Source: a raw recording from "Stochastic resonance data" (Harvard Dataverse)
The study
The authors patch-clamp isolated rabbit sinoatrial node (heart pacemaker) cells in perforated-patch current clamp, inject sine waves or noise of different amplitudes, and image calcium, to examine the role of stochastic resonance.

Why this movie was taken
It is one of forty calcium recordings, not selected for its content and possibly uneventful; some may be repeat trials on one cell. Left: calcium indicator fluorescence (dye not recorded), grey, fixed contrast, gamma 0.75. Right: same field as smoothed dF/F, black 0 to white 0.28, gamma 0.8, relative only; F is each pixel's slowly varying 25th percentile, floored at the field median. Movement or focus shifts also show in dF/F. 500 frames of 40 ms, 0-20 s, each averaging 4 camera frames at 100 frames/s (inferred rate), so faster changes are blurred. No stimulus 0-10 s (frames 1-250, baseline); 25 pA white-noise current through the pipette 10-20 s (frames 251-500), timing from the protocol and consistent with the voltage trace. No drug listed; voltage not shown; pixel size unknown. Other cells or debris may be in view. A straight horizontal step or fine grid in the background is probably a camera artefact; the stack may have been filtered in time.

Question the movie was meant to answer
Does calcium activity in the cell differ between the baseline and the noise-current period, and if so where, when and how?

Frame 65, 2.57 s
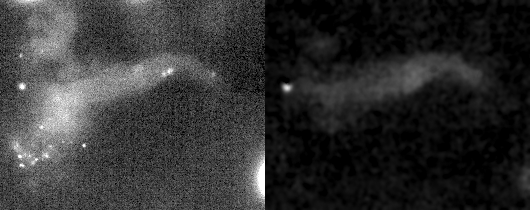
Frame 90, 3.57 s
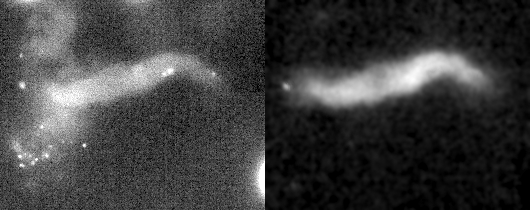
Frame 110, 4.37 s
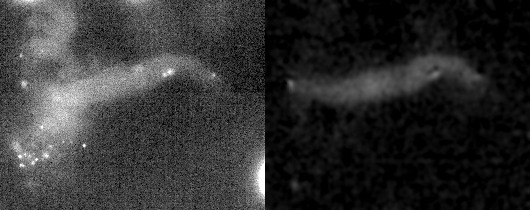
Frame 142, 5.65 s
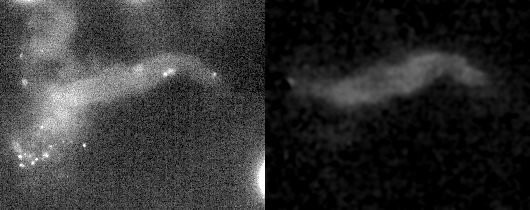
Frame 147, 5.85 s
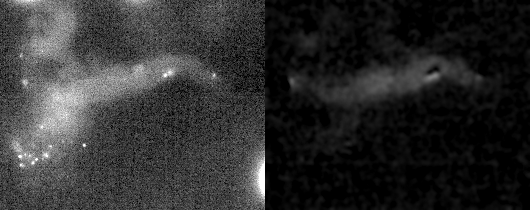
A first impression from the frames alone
Abortive rises resemble the foot of real beats, suggesting a shared intermediate state. Seen: several beats pass through an even, dim, end-to-end rise for one or more frames before jumping to full size (2.57 to 2.65, 7.17-7.21 to 7.25, 8.94 to 9.02, 19.28 to 19.36 s). These feet look like the beatless rises in brightness and extent, for example 16.55 s. Inference: the cell may reach a partly activated state, from low-threshold calcium current or near-synchronous small releases, that either ignites or fades. The beatless rises would then be failed beats rather than a separate event. Frame averaging could create some feet from a sharp upstroke.

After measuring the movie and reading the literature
Some beats start like failed calcium rises
In one rabbit pacemaker cell, 4 of 15 beats began with a clear faint calcium rise resembling 21 small rises that faded without a beat, while most other beats had little or no such lead-in; lead-ins and missed beats of this kind have been published before.

Three tests that the claim needs could not be run: simultaneous voltage, the unaveraged 100 frames/s images, and channel or release block. Two tests went partly against it: most beats have no clear lead-in, and rises that ignite become steeper than failed ones from a level of 0.14 upwards (p = 0.006 there), although that comparison includes upstroke frames.

A slow, irregular pacemaker cell fired 15 whole-cell calcium transients in 20 s and showed 21 small rises without a beat, 7 before and 14 during the noise current. The small rises are real: two halves of the pixels agree (r = 0.998), and movement and background do not explain them.

Four of 15 beats (0.36, 2.65, 3.57 and 11.83 s) have a clear multi-frame lead-in, at 0.195-0.24 where a sub-frame-shifted footless beat gives at most 0.036. Frame averaging therefore cannot make these four. It can make much of the reader's examples at 8.94 and 19.28 s; 7.17 s is weak and 2.57 s sound. Compared at matched time since the last beat, the pre-beat level is raised at 80 ms (p = 0.024, 3 of 13 beats beyond the 95th percentile) but not at 120 or 160 ms.

Where lead-ins exist they resemble the failed rises. Nine feet and 12 failed rises do not differ in pattern along the cell (p = 0.67), though power is low, and both contain hot spots, so neither is fully even. At the 0.10 crossing, 13 of 37 become beats with no detectable slope difference, but the interval is wide. A required intermediate state is not supported: pre-beat levels run from 0.03 to 0.24, and one beat has no foot. Of four other movies, only 588 has both feet and failed rises, and its one beat started below many of its failed rises.

The likely explanation, about 0.6, is graded late-diastolic release coupled to voltage. The release, the coupling and any role for Cav1.3 are inferred. Chance beats on a fluctuating baseline remain a serious rival for most beats. Feet tended to be lower during noise, on 8 versus 7 beats; this is a lead only.

The kind of event is known. Missed ignitions preceded by failed escalation of the local-release ensemble were shown in guinea pig cells with voltage (PMC8063038), and the variable late diastolic elevation in rabbit cells (PMC3695077). The source paper reports subthreshold calcium and voltage signals amplified by noise in dormant cells. What is left is a comparison within one firing cell.

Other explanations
1) Chance: beats arise on a fluctuating baseline and the resemblance is trivial. For: 11 of 15 pre-levels within the quiet range; phase-matched elevation absent at -120 and -160 ms. Against: -80 ms elevation survives phase matching (p = 0.024), 3 of 13 at or above the 95th percentile. About 0.25 overall; plausible for most beats.
2) Frame averaging of a sharp upstroke. For: explains much of 8.94 and 19.28 s, and possibly the slope divergence above 0.14. Against: a shifted footless beat gives at most 0.036 at -80 ms; averaging 4 camera frames cannot give the multi-frame climbs at 2.57 and 3.57 s. About 0.1 as a full explanation.
3) Temporal filtering by the depositors or slow indicator. Against: would give all 15 beats a foot; 15.64 s has none. The template itself carries any filtering. 0.05.
4) Direct voltage-gated entry from injected current. For: 14 of 21 failed rises fall in noise. Against as sole cause: 7 of 21 and three of the four clear feet are in baseline. Untestable without voltage; a contributor rather than exclusive.
5) Motion, focus, scatter: spots and background near rest. 0.03.

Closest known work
Nearest: PMC8063038 (opened at passages): guinea pig sinoatrial cells with voltage; two missed ignitions in Fig 4C preceded by failed escalation of the local-release ensemble. Same idea of failed beats; differs in species, cAMP-stimulated dormant cells, no noise current.
PMC3695077 (opened at passages): rabbit cells, 2D camera and perforated patch; variable late diastolic calcium elevation before beats formed by a local-release ensemble. Same as the foot; failed beats not the focus.
PMC8997967 (opened at passages): Cav1.3 inhibition disrupts local-release synchronisation in mouse cells; mechanism only.
PMC13174630 (source, opened): subthreshold calcium and voltage signals amplified by noise.
PMC4327306: abstract only, review.
Left as new: only the within-cell comparison of feet with failed rises in one slow-firing rabbit cell, without voltage.

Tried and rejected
Equal slopes at every level: rejected, they differ at 0.14-0.18 (p = 0.004-0.019); foot-only subset inconclusive. Foot in every beat: rejected, 4 of 15 clear. Phase-matched elevation earlier than -80 ms: none. Foot level predicting beat size: rho 0.24, p = 0.38. Larger failed rises in noise: p = 0.25. Different spatial pattern: p = 0.67. Deposited dF/F panel alone: clipped at zero and saturated at peaks. Interval multiples of about 0.75 s: too few to test. Far-tip segment excluded as noisy. Not runnable: voltage, unaveraged frames, drugs.

